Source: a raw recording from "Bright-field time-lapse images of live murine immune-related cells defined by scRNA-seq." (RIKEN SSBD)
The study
The depositors filmed single live mouse cells in bright field, then isolated each with an automated cell picker and profiled it by single-cell RNA sequencing, which gave its type. One set covers three cell lines (T cell, leukemia, hematopoietic progenitor); the other covers primary peripheral blood mononuclear cells (CD4+ T, CD8+ T and B cells).

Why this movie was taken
It is one recording of many in a collection pairing label-free movies with sequencing-defined cell types; it was not chosen for a particular event and may be uneventful. It follows one primary blood cell, later typed as a B cell. No treatment, stimulus or control is recorded; medium, temperature and substrate are unknown. Greyscale transmitted light, 20x objective, one focal plane; brightness is optical contrast and depends on focus, not a reporter. 30 frames, 1 min apart, 0 to 29 min. The field is 32 x 32 µm, enlarged 4x to 0.08 µm per pixel, with fixed contrast and no frames dropped or averaged. The crop appears to be re-centred on the cell in each frame (inferred), so travel across the dish cannot be read. Any other cell in view is of unknown type.

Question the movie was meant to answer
What do the cell's outline, size and internal texture look like in bright field, and do they change over 29 min?

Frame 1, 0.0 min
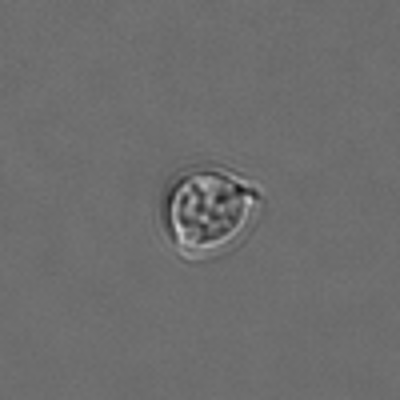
This is a single mouse blood lymphocyte, later typed by its transcriptome as a B cell. A resting B cell is mostly nucleus, wrapped in a thin shell of cytoplasm with a few mitochondria and vesicles. Beneath the plasma membrane lies an actin-myosin cortex linked to it by ERM proteins. From other work, cortical tension keeps an unpolarised lymphocyte round, while polarised cells push actin at a front and gather a contractile rear, the uropod. With no recorded stimulus, the movie asks how much shape and texture this cell changes by itself over 29 min, and whether it looks quiescent, motile or failing.

At the start the cell is small, about 6-7 µm across, as expected for a resting lymphocyte rather than an enlarged blast. It is not round: the body tapers to one short, dense, pointed tip, so its cortex is already asymmetric. That tip could be a uropod, a small protrusion or an attachment point; one frame cannot say which. The outline is otherwise smooth and unbroken, without obvious blebs, arguing against overt death. The mottled interior probably combines clumped chromatin with overlying organelles, which unlabelled bright field cannot separate. A faint rim opposite the tip could be thin cytoplasm or just diffraction.

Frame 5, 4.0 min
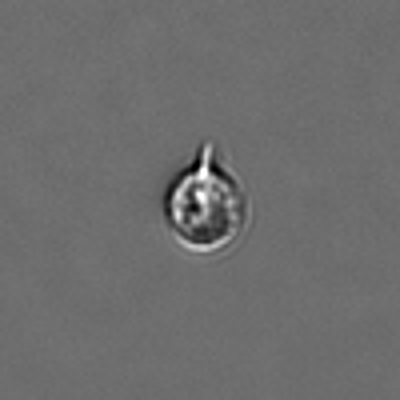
The B cell's outline changes every minute, yet one pole is kept for part of this interval, so the cell is neither inert nor wholly without direction. By 1 min a thin spike stands about 40° around from the first pointed tip, with a hazy trace still at the tip's old place, so it may be a second process and not the old tip carried round. At 2 min processes stand at two nearly opposite poles. By 3 min only one is drawn out, with a pear-shaped body behind it, and now a straight process about 2-2.5 µm long leaves a nearly round body at that same pole. Its direction holds within about 10° from 2 to 4 min, so it is probably one structure.

The processes probably contain bundled actin: lymphocyte microvilli are built on actin bundles and range from 100 nm to several microns long (PMC7516127), but a membrane tether or retraction fibre would look similar. Rolling could bring a process into or out of view. The body stays about 6-7 µm across without blebs, arguing against swelling or overt death; its altered texture may reflect rotation or focus as much as organelle movement.

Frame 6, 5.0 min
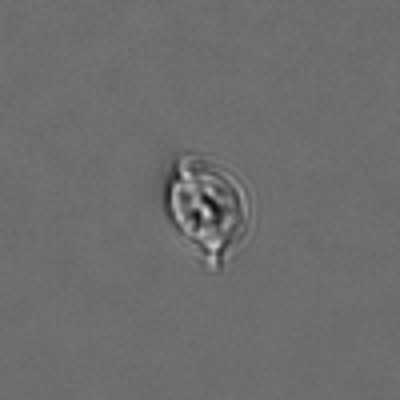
The B cell again has protrusions at two nearly opposite poles. Where the straight process stood a minute ago there is now a shorter, curved one, and the far pole, smoothly rounded before, tapers into a stubby process nearly 2 µm long. The curved one is probably the old process shortened and bent, with the other newly grown or newly in view; actin-based protrusions in other cells can extend or retract by microns within a minute. A tumbling cell could also have swung the straight process around, so identity cannot be proved across this gap.

The cone at the base of the new process suggests that cortex and cytoplasm are drawn into it, more than a bare membrane tether would show. Beside the curved process, a pale arc caps the body, possibly a thin ruffle of cytoplasm, though weaker contrast and diffraction fringes suggest a focus change too. One pole has now carried a process for about three minutes, turned by only some 20°, while the opposite pole has come and gone. That fits one fairly steady pole with a transient partner better than polarity that is lost each minute.

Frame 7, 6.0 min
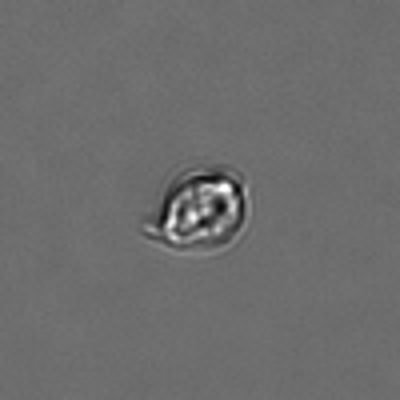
The B cell has gone from two drawn-out poles back to one, so its second bout of bipolarity lasted no longer than about a minute or two. A single thin process, about 1.5-2 µm long, now leaves the lower flank almost tangentially, from a slightly narrowed end of an oval body. It stands roughly a quarter-turn from both poles of a minute ago, so the pole held for the previous three minutes is no longer marked. The stubby process and its broad cone are gone from the profile, and that end of the body is rounded, as if cortical tension had pulled the cytoplasm back in.

The process could be either earlier one, swung round as the cell turned, or a new one; a minute between frames is too long to tell. With little cone at its base, it looks more like a filopodium or membrane tether than a uropod.

The pale cap has gone while the whole edge has sharpened, which favours a focus or orientation change over retraction of a ruffle. The body, about 7 by 5.5 µm and unblebbed, shows no swelling or overt damage.

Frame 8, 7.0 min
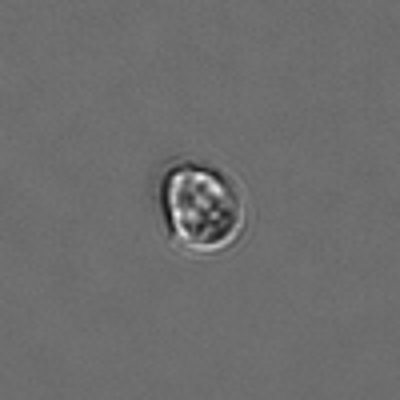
The B cell shows no long process in profile for the first time, though its body is still an oval, about 7 by 5.5 µm. The thin process that left its lower flank a minute ago is gone, and only a small corner remains on the margin near its former base. Retraction fits: losing actin support, or the pull of membrane and cortical tension, could draw in 1.5 µm within a minute. The process could equally have swung above or below the focal plane, because the body's long axis now points in a different direction and the internal mottling is rearranged, as if the cell had rolled or reshaped.

The cell narrows slightly toward one end, where a tiny nub may be a new or shortened protrusion. The pale crescent on the opposite side lies where the rim has been brighter in every frame so far, whichever way the processes point, so it is mostly uneven illumination or focus and not evidence of a cytoplasmic cap. Without blebs or enlargement, the cell shows no swelling or overt damage.

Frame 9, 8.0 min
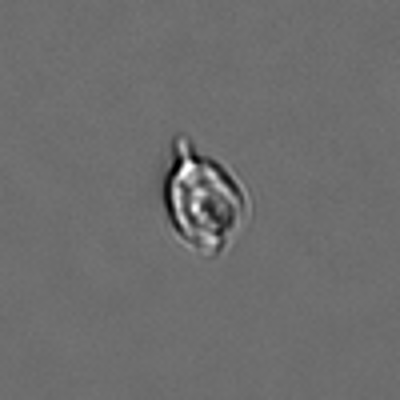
The B cell has broken its compact shape and drawn out both ends, its third two-poled form in eight minutes. A process about 2 µm long now stands where the margin carried a tiny nub a minute ago, so the nub was probably its base or an early stage. Actin growth could extend it this fast, but a process tilting into the focal plane would look the same. The body tapers into its base, suggesting that cortex and cytoplasm are drawn in, as with the earlier coned process.

The opposite pole carries a blunt, pale lobe about 1.5 µm wide, set off by a notch and different from the thin processes. It could be a small pseudopod or a bleb, where pressure pushes out weakly attached membrane; a single lobe does not indicate death. The body lengthens to roughly 7.5-8 µm while narrowing slightly, which fits reshaping or a turned view better than swelling. Whether the lobe becomes a stable front remains open.

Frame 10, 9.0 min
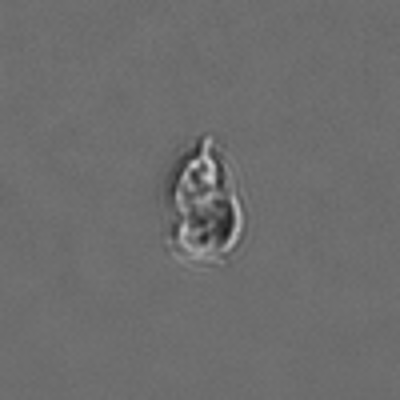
The B cell keeps its long axis and becomes more strongly polarised, narrowing into a pear with a shallow waist. A process about 1.5-2 µm long still leaves the same pole, now tilted the other way. It is probably the same one, so this axis has held for at least a minute and is, like the pole kept from 2 to 5 min, more than a one-frame event.

The body is still about 8 µm long, but the half bearing the process is only about 3.5 µm wide and the opposite half about 5 µm. Myosin contraction around the narrow half could push cytoplasm, and perhaps the deformable nucleus, into the broad end. Crawling lymphocytes show a similar narrow rear with a uropod, but without displacement this cell's front and rear cannot be assigned.

The blunt lobe is no longer distinct; it may have widened into the broad end or retracted. Faint arcs beyond that end could be a thin lamella, but the changed edge contrast makes defocus fringes equally likely and prevents reading the altered mottling as organelle movement.

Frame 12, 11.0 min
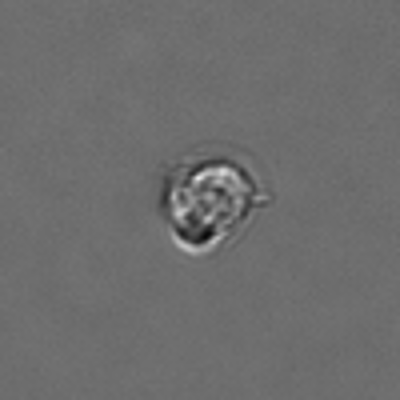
The B cell loses its waist within a minute while keeping its process, then by 11 min has changed its geometry again. At 10 min the body shortens from about 8 to 6.5 µm into a smooth egg, as if the contraction around the narrow half had relaxed and cortical tension had evened out the shape; a tilted view could add to the shortening. The process, still about 2 µm long, holds the narrow pole, so this polarity probably lasts at least two minutes. A knob about 1 µm wide at the broad end could be a small bleb or ruffle, and it is not evident a minute later.

At 11 min a shorter process, about 1.5 µm, leaves roughly a quarter-turn away, on the flank of a broader body. The blunt end has moved less, or is a different bulge. Its pale edge cannot settle which, because it lies on the side where the rim has been brighter in every frame so far, whichever way the cell points. A flat turn with some reshaping, rolling out of plane, and retraction with regrowth all remain possible. The cell shows no sustained swelling or widespread blebbing.

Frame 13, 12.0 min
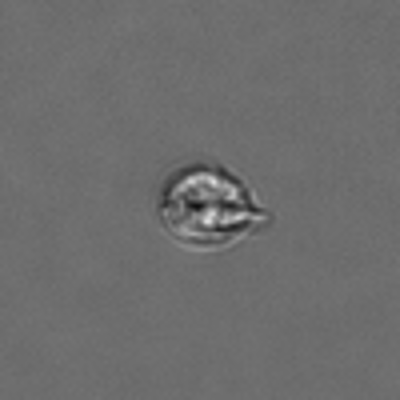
The B cell has reorganised around its process: what was a thin projection from the flank of a broad body is now the point of a teardrop. The process leaves the same side as a minute ago and is still only about 1-1.5 µm long, so it is probably the same structure. Its base has widened into a cone, which suggests that cortex and cytoplasm have been drawn in, and the blunt, pale-rimmed end a quarter-turn away has flattened into a smooth curve. Cortical flow or myosin tension toward the process could shift the axis this way, as could pull from an attached tip; rolling would also bring the taper into profile.

The interior has changed from scattered mottling to bands running roughly toward the process. A nuclear fold or organelles gathered toward the tapered end could produce them, but focus or lensing by the new shape could too. The body, about 7 µm across and without obvious blebs, shows no swelling.

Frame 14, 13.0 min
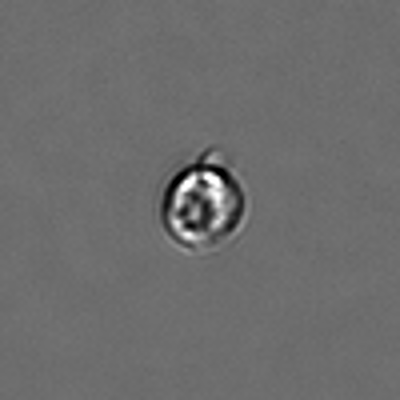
The B cell has lost its teardrop shape and rounded up, so drawing the body toward the process was brief and did not establish a lasting rear. The cone is gone and that flank is now smoothly convex, as expected if local contraction or pull from the tip eased and cortical tension restored a rounder form. A process about 1.5-2 µm long now leaves the margin roughly a quarter-turn away, slanting off the body with little cone at its base. The old process may have been carried there as the cell rolled, or it may have retracted while a new one grew. A faint pale wedge along one side could be a small membrane web, or just a diffraction fringe.

The bands have given way to dark patches around a paler centre, which argues against a lasting organelle alignment. The much heavier rim points to a focus change or a rounder, thicker cell. At about 6.5-7 µm across and without blebs, it shows no swelling or overt damage.

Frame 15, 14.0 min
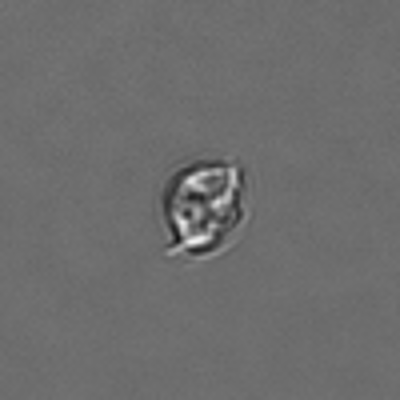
The B cell's rounding was brief: within a minute it has become an angular, lemon-like body, about 7.5-8 µm long and 6 µm wide. A thin, straight process about 1.5 µm long now leaves one tapered end, almost opposite where the last one stood. The cell may have rolled and carried the process round, or retracted it and grown another. The other end forms a corner without a distinct process, so cortex and cytoplasm seem drawn toward both ends, unlike the earlier two-poled forms, where each end carried a process or lobe.

One flank is a smooth arc, while the other is uneven, with a shallow notch and a small bulge. Patchy myosin contraction, or small ruffles or folds of membrane, could produce this; one slight bulge is not the widespread blebbing of a dying cell. The weaker rim and rearranged mottling fit a changed view or focus, so part of the earlier rounding may have been a tilted view rather than cortical relaxation.

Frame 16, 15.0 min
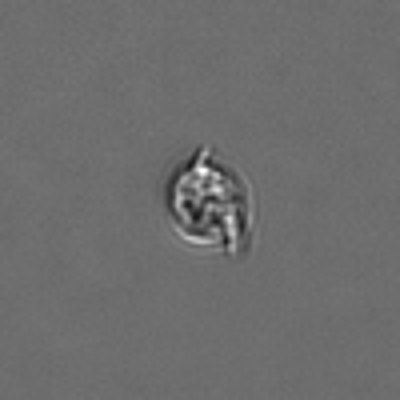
The B cell again carries two processes at nearly opposite poles, for the fourth time, while its body rounds from an angular lemon to about 7 µm across. Both poles lie roughly 40-60° round in the same direction from the pointed ends a minute ago. Whole-cell turning would therefore explain much of the change, with the former corner growing a process or bringing one into view. Retraction and regrowth at new sites remains possible.

One process, about 1.5 µm long, rises from a slightly coned base, as if cortex is drawn into it. The other seems to cross the body: a straight streak about 3 µm long, with only its last micron beyond the margin. It is probably rooted on the upper or lower surface, although a membrane fold lined up with it could look similar. This strengthens the earlier suspicion that processes can be hidden by orientation, so their disappearance need not mean retraction. The pale crescent along one flank lies on the side where the rim is usually brighter, so it gives no good evidence of cytoplasm there.

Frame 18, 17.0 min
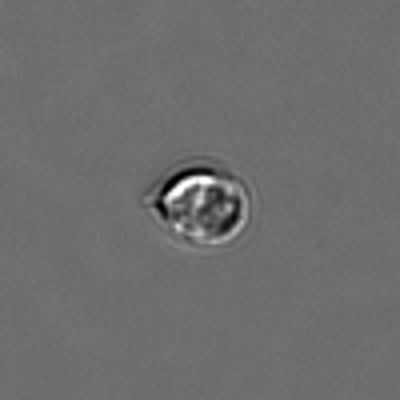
The B cell loses its fourth two-poled form within two minutes and returns to a single short tip. At 16 min the process that had seemed to cross the body stands clear of the flank, about 1.5-2 µm long and pointing outward, while its partner has shrunk to a nub. Unequal changes at the two poles suggest local retraction or bending as well as whole-cell turning.

The pale arc along the flank then spans the gap between the two processes instead of following the body edge. It lies off the side where the rim is usually bright, so it could be an actin-supported veil or ruffle of thin cytoplasm, but it is doubled like a diffraction fringe and stays doubtful.

By 17 min veil and flank process are gone from view, and the body is a smooth oval about 7.5 by 6 µm, tapering to a tip about 1 µm long. Retraction under cortical tension fits, but rolling could hide both. The dark rim is heavier on the same side where it usually lies, which points to a focus or height change more than to a new asymmetry of the cell, so the clearer mottling cannot be read as organelle movement.

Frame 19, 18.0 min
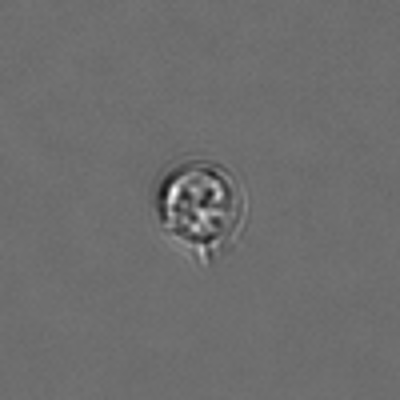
The B cell gives up its tapered oval and rounds to about 6-6.5 µm, while a straight process about 1.5-2 µm long now stands roughly a quarter-turn from the former tip. The shading of the rim has not turned with it; it keeps the same side as before, so it belongs to the illumination and says nothing about whether the cell turned. Turning alone would have kept the taper, whereas this process leaves a rounded body with little cone. Relaxed local contraction, letting cortical tension restore the curve, could account for that, as could a rolled view. Retraction of the old tip and growth of a new filopodium-like process also fits.

On one flank a faint arc lies about 1 µm outside the dense body, farther out than the fringes elsewhere. It could be the edge of a thin cytoplasmic veil, perhaps the one lost from view at 17 min, but defocus could still produce it. The mottling is rearranged too, as turning or refocusing would do. No swelling or blebs suggest injury.

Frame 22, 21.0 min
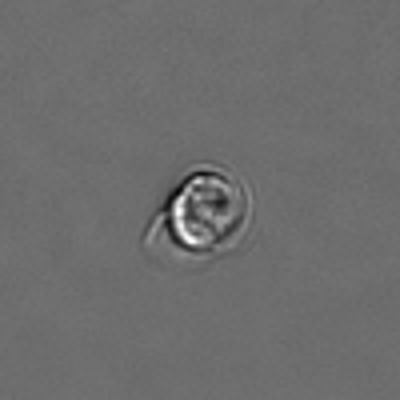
The B cell holds its process in one place for a minute and then shows a different pole. At 19 min the process, straight a minute earlier, has moved about 50° around the margin and bends sharply, so it is probably flexible, like a tether or sparsely bundled filopodium, rather than a stiff spike. By 20 min it keeps that position but lies nearly tangential, continuous with a bright ridge along the flank. That could be a process folded against the surface or a crease in the cortex. The opposite pole then becomes a blunt corner with a tiny nub.

At 21 min the first process is no longer visible, and a straight one about 2.5-3 µm long, among the longest so far, leaves close to where the nub stood. Growth from that site while the other retracted or hid against the body fits better than a simple flat turn, though rolling remains possible. The body rounds again to about 6-6.5 µm, as restored cortical tension would do. The outer arc seen at 18 min is still there at 19 min, where it runs along the flank into the base of the process, and an arc lies on the far flank at 21 min. Its link to the process favours a membrane veil or a process lying along the surface, but a fringe is not excluded. No blebbing or swelling suggests injury.

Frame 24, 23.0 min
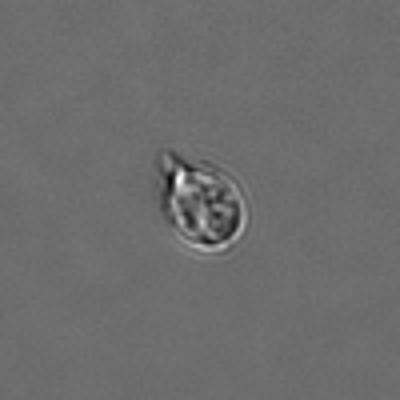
The B cell briefly loses its process from view, then becomes sharply one-poled again within the next minute. At 22 min it is a smooth oval about 7 by 6 µm, and the long process of a minute earlier is gone from the profile. Retraction of nearly 3 µm is possible, but the process could equally be hidden above or below the body.

By 23 min a tapered process about 2 µm long leaves the margin roughly 50° around from the previous base, pointing in a quite different direction. Its broad cone suggests that cortex and cytoplasm are drawn into it, unlike the thin process at 21 min. Local myosin contraction or pull from an attached tip could do this; a rolled view could also expose the taper. The shape recalls the teardrop at 12 min and is uropod-like, but one frame cannot establish a lasting rear.

The mottling goes from fine and granular to coarser patches, which turning or refocusing could explain. The far margin stays smooth, with no sign of swelling or blebbing.

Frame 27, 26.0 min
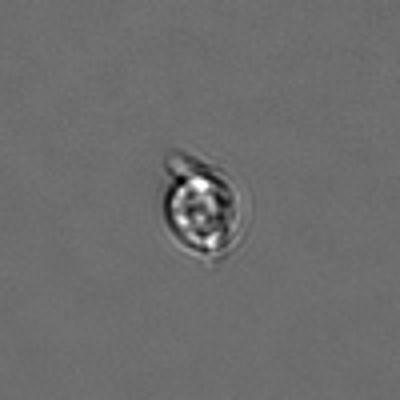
The coned pole of the B cell is gone from its profile within a minute, so the uropod-like shape was not held in view as a stable rear would be. At 24 min the body is nearly round, about 6 µm across, with only a small nub on one flank. Relaxed contraction and cortical tension could do this, or the process may have swung toward or away from the viewer, in which case the pole was hidden and not lost.

By 25 min the cell is angular, with one flattened side ending in a short corner process, as if the cortex were pulled taut toward it. The pale outer band on the opposite side lies where this cell's rim is usually brighter, so it is weak evidence for a cytoplasmic veil.

At 26 min a blunter lobe, about 1.5 µm long and over 1 µm wide, stands near the direction of the 23 min process and continues into a band along one flank. This suggests a membrane fold or ruffle more than a filopodium, though a small bleb or a tilted view is possible. A faint nub marks the opposite pole. The body has not swollen, and one lobe does not indicate death.

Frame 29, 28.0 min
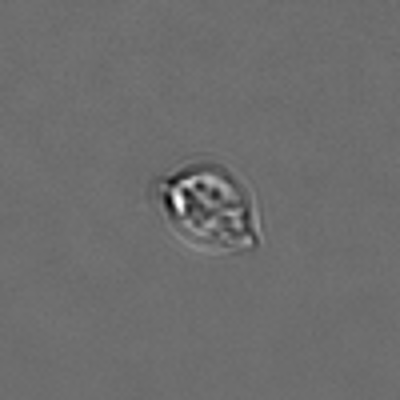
The B cell replaces its blunt lobe with a thin process, then draws its whole body out toward a new point, making one of its longest shapes so far. At 27 min the body is nearly round, about 6 µm across, with a process 1.5-2 µm long rising from an uneven shoulder. The lobe may have been a fold or ruffle that collapsed into this narrower form, or one seen face-on and now edge-on; a bleb could also have retracted within a minute.

By 28 min the body is roughly 8-8.5 µm long and tapers to a short tip far around the margin. Turning may have carried the process there, but lengthening and a broad taper suggest that contraction, or pull from an attached tip, also reshaped the cell. A pale sheet runs along one flank into the tip, probably a thin web of membrane. The opposite end forms a dense corner with a nub. Two dark spots inside could be organelles or chromatin. The width stays near 6 µm, without blebs.

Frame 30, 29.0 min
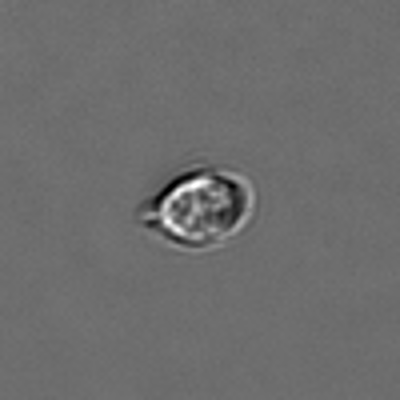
The B cell reverses its polarity in profile within a minute, while its long axis turns by only about 35°. The end drawn to a point at 28 min is now broad and smoothly rounded, while a process about 1.5-2 µm long leaves the opposite end, about 30° from where the nub stood. The nub may have grown as the old tip and its web retracted, but end-over-end rolling could carry the same process across. The body shortens to about 7.5 by 6 µm, as expected if the pull toward the old tip eased. The pale crescent capping the broad end lies partly on the usual bright side of the rim, so it could be thin cytoplasm but is poor evidence for it. The two dark spots are no longer distinct, so they were not a texture feature that persists through turning or refocusing.

Over 29 min the cell keeps its resting size, without sustained swelling or widespread blebbing, while its outline changes almost every minute. At least one process is seen in nearly every frame, sometimes at one pole for two or three minutes (2-5 and 8-10 min). The waisted, angular and two-poled bodies suggest a live, active cortex. Whether the cell keeps making and losing poles, or carries a longer-lived process round as it rolls, is open; migration cannot be judged in this re-centred view.

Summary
This primary mouse B cell keeps a small, nucleus-filled body while its outline changes almost every minute. Cortical tension, known from other work to hold lymphocytes round, probably competes here with local actin growth, myosin contraction or pull from attached tips.

The cell starts with one pointed tip (0 min), then alternates between compact shapes (1, 13, 21, 24 min) and drawn-out ones. It forms two-poled outlines at 2, 5, 8 and 15 min, a waisted pear at 9 min, a teardrop at 12 min, a coned pole at 23 min and another long, pointed body at 28 min; the longest bodies reach about 8-8.5 µm. Thin processes, mostly 1.5-2 µm and up to about 3 µm (21 min), appear around the whole margin. A process keeps one pole from 2 to 5 min and again from 8 to 10 min, but none clearly stays in place longer. By 29 min the cell is an egg with one short process. Rolling, which one focal plane cannot separate from growth and retraction, probably accounts for part of this, so one longer-lived process carried round is not excluded.

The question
The movie answers this partly. The outline is clear and changes throughout: tapered at 0 min, two-poled at 8 min, nearly round at 13 and 21 min with one process, and egg-shaped at 29 min. This is not typical of the few companion recordings examined: three other B cells stayed nearly round, with an outgrowth only now and then. Size is fairly clear: the body is usually 6-7 µm across and lengthens to about 8 µm when drawn out, and its projected area is the same in the first and last five minutes, although volume cannot be measured from one plane. Texture is answered poorly. The mottling differs as much after 1 min as after 12, and does so in the rounder B cells too, so focus, rolling and lensing could produce it, and neither organelle nor chromatin movement is shown. The brighter side of the rim keeps one direction throughout, whichever way the processes point, so it reports illumination and not the cell. One cell cannot define a B-cell signature.

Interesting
1. The cell polarises repeatedly without visibly keeping a rear (12, 23, 28 min). This could mean polarity machinery that is active but lacks a stabilising cue, such as chemokine or adhesion; resting human T cells without chemokine are mostly spherical (PMC3619129). The main process shifts by about 90° in a typical minute. Thermal rolling of an unattached sphere this size would turn it by an estimated 40-50°, so rolling matters but may not be enough; flow or a push could add to it. I am fairly sure of the instability in profile, unsure of the cause. Test: label actin, myosin and ERM proteins, film in 3D every few seconds, and add CXCL13 or ICAM-1.

2. Thin processes recur and one bends sharply (19 min). They could be filopodia, long microvilli or membrane tethers, possibly one process carried around by rolling. Lymphocyte microvilli can reach several microns, and latrunculin removes most of them within a minute (PMC7516127). I am sure the processes exist, unsure of their identity. Test: membrane and actin labels with fast 3D imaging, with and without latrunculin.

3. A pale arc sometimes lies outside the dense body; at 16 min it spans two processes and at 19 min it runs into the base of one. It could be a thin cytoplasmic veil that helps sample surroundings. My confidence is low, since diffraction can mimic it, and other pale crescents fall on the side of fixed brighter rim. Test: a membrane dye with a focal stack.

